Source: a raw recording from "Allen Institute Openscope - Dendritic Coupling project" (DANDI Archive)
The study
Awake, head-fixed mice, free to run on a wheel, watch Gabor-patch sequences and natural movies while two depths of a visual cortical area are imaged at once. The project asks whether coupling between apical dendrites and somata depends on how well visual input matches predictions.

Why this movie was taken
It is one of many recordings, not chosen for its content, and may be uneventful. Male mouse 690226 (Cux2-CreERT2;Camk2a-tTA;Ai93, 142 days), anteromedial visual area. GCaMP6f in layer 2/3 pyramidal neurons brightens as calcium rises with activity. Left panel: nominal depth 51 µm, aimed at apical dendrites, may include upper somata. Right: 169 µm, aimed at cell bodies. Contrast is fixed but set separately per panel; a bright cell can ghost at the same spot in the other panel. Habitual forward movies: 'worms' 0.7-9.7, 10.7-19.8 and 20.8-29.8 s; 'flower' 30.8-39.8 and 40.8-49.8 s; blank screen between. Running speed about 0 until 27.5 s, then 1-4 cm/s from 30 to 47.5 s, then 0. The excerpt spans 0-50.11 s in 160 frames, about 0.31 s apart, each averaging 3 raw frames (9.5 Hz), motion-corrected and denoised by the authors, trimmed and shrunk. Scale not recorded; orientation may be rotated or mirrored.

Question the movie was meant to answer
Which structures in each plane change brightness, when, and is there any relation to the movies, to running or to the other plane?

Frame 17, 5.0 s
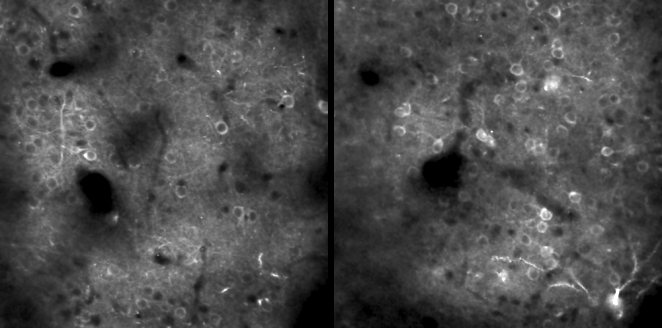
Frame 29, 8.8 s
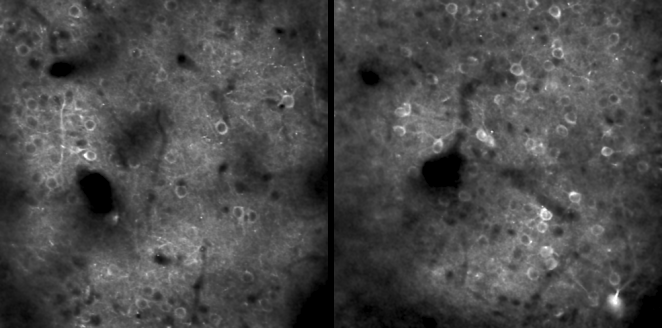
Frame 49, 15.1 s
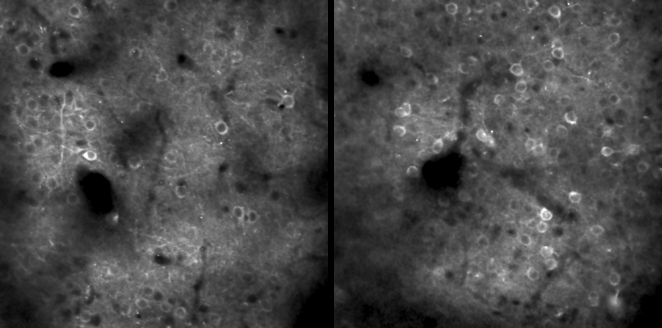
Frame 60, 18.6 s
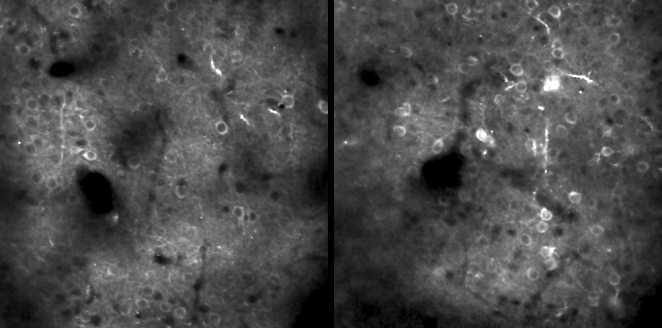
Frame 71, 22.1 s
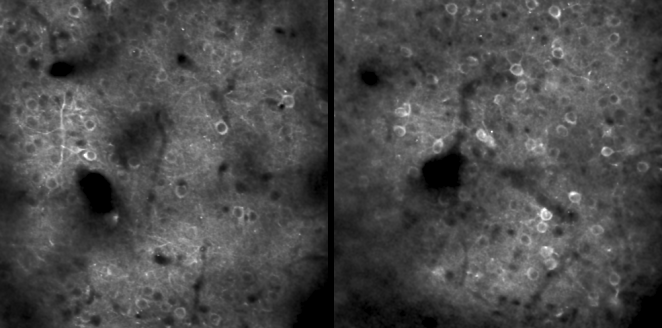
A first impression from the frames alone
One shallow dendrite lights along its whole visible length about 2 s into all three worms showings. The frames show bright events at 2.5-2.8, 12.0-12.9 and 22.7-23.0 s. The dendrite is dim at the matching time in flower, and no deep soma consistently accompanies it. Inference: a reliable movie-locked response, either invaded from an out-of-view soma or generated in the dendrite. Three repeats in one excerpt are still few, and the second event starts earlier and lasts longer.

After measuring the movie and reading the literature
One dendrite brightens early in each worms movie
In one mouse, one branched dendrite lit up about 1.2-2.5 seconds into three of three showings of one film clip and in none of two showings of another that came later, so its timing repeats but the film content itself is not proven to be the cause.

The decisive test, worms shown after or between flower clips in this field, is not available, and the parent soma is not imaged. What follows concerns one arbor in one mouse.

The event is real. A branched arbor near the large vessel brightens as a whole early in 3 of 3 worms showings. At its junction, away from a neighbouring cell, the signal rises by about 0.5 each time, half-rise 1.56, 1.23 and 1.67 s after onset. Peaks are clipped by the display, so amplitudes are lower bounds. The second event starts earlier and comes in two steps. Smaller rises occur later in worms (0.07-0.14), so activity is mainly, not only, at this moment.

Chance is unlikely. Shifting showings at random gives this agreement in about 0.4% of cases, and three random onsets fall this close in 0.6-1.7%. The arbor beats the best of 373 candidate peaks under shifting, though nine of the ten reliable peaks are this arbor, leaving only one other structure. The reader chose it because it repeated.

Could the processing have made it? Denoising and averaging of three frames can smear timing by a few tenths of a second and spread signal between adjacent branches, but cannot plausibly place an event of this size in three separate showings. The excerpt is a real limit: it holds few showings in one order. Motion and brightness changes are negligible.

Is it the film? The junction stays at zero in 2 of 2 flower showings, which argues against a general onset response. But worms always came first, and running began as it ended. If showings were interchangeable, this split would arise 1 time in 10. Lack of decline across worms showings favours content. In a next-day recording of the same field the arbor is visible and silent during blank and Gabor, with slightly lower junction contrast, so a small focus change remains possible.

Does the soma fire too? Unknown. The cell directly beneath fires in only 1 of 3, late, and is probably not the parent. A deep spot joins 3 of 3 but also fires alone. Arbor-wide synchrony usually accompanies somatic firing, by analogy with layer 5; that is inference.

Similar repeats occur above chance in other recordings here, though not for flower in mouse 661749. Sparse, time-precise episodes to repeated films are known in V1 layer 2/3, and AM-PM neurons are largely movie-tuned. What is left as new is only the example: a near-surface AM arbor.

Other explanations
1. Order, running or state: the cell stopped responding later in the excerpt. About 12%. For: worms and flower are confounded with time and running; exchangeability 1 in 10. Against: no decline over worms showings (0.54, 0.48, 0.53).
2. Response to any movie onset: about 4%. Against: blob about 0 in 2 of 2 flower showings.
3. Chance alignment of spontaneous events: about 4%. For: n=3 and reader selection. Against: p about 0.004-0.017 and family-wise maximum r 0.66.
4. Motion, display or crosstalk: about 1%. Against: zero shift; deep-panel change under the mask 21-48 raw units against 685-845 in the dendrite.
5. Dendrite-only event without somatic firing (cuts across the above): about 15%. For: no deep soma follows 3 of 3 events. The soma under the blob, (60-63,130), fires in 1 of 3, peaking about 1 s after the dendrite, while it fades. Against: that makes it an unlikely parent; the parent may lie between the planes or outside the field.
6. Deep spot (11,142) as parent trunk: not supported. It co-rises in 3 of 3 (r 0.68), but also fires at about 18.3 s while the dendrite is silent and lags in event 3.

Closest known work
Nearest: PMC8397750 (opened, passages). V1 L2/3 cells respond to a repeated natural movie with sparse episodes precise in time. Same: sparse time-locked calcium episode in L2/3. Differs: V1 cells over weeks, against one AM arbor and three showings. Left as new: only that the structure is a near-surface arbor in AM.
PMC10619982 (opened, passages): 97% of LGN, V1 and AM-PM neurons are movie-selective; AM-PM about 6 movie-fields per cell. Same: AM, movie-locked. Differs: no dendrites.
PMC6974354 (opened, passages): L5 tuft transients are mostly global (sibling-branch r 0.92), almost all also visible in the soma. Same: arbor-wide synchrony. Differs: layer 5 V1, soma identified, gratings.
PMC10192216 (opened, passages): same mouse line, L2/3 dendrites at 50-75 um and somata at 175 um in V1; no movie-locked dendrite in passages read.
PMC10860604 (not opened, abstract only): soma versus dendrite responses to pattern violations.

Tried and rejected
Deep partner search: only the spot at (11,142) passed, then failed on its extra 18.3 s event. A shallow spot at (19,141) has a nearly identical trace (r 0.97): crosstalk or one process seen twice, unresolved. Branch order: below time resolution. Population-wide response at this worms latency: 1-8% of shallow peaks per showing against about 3% expected; the 8% is the first showing and peaks on this arbor are counted several times. The 32.5 s bump as flower response: neighbour spill. Counting 10 reliable peaks as 10 structures: rejected, 9 are one arbor.

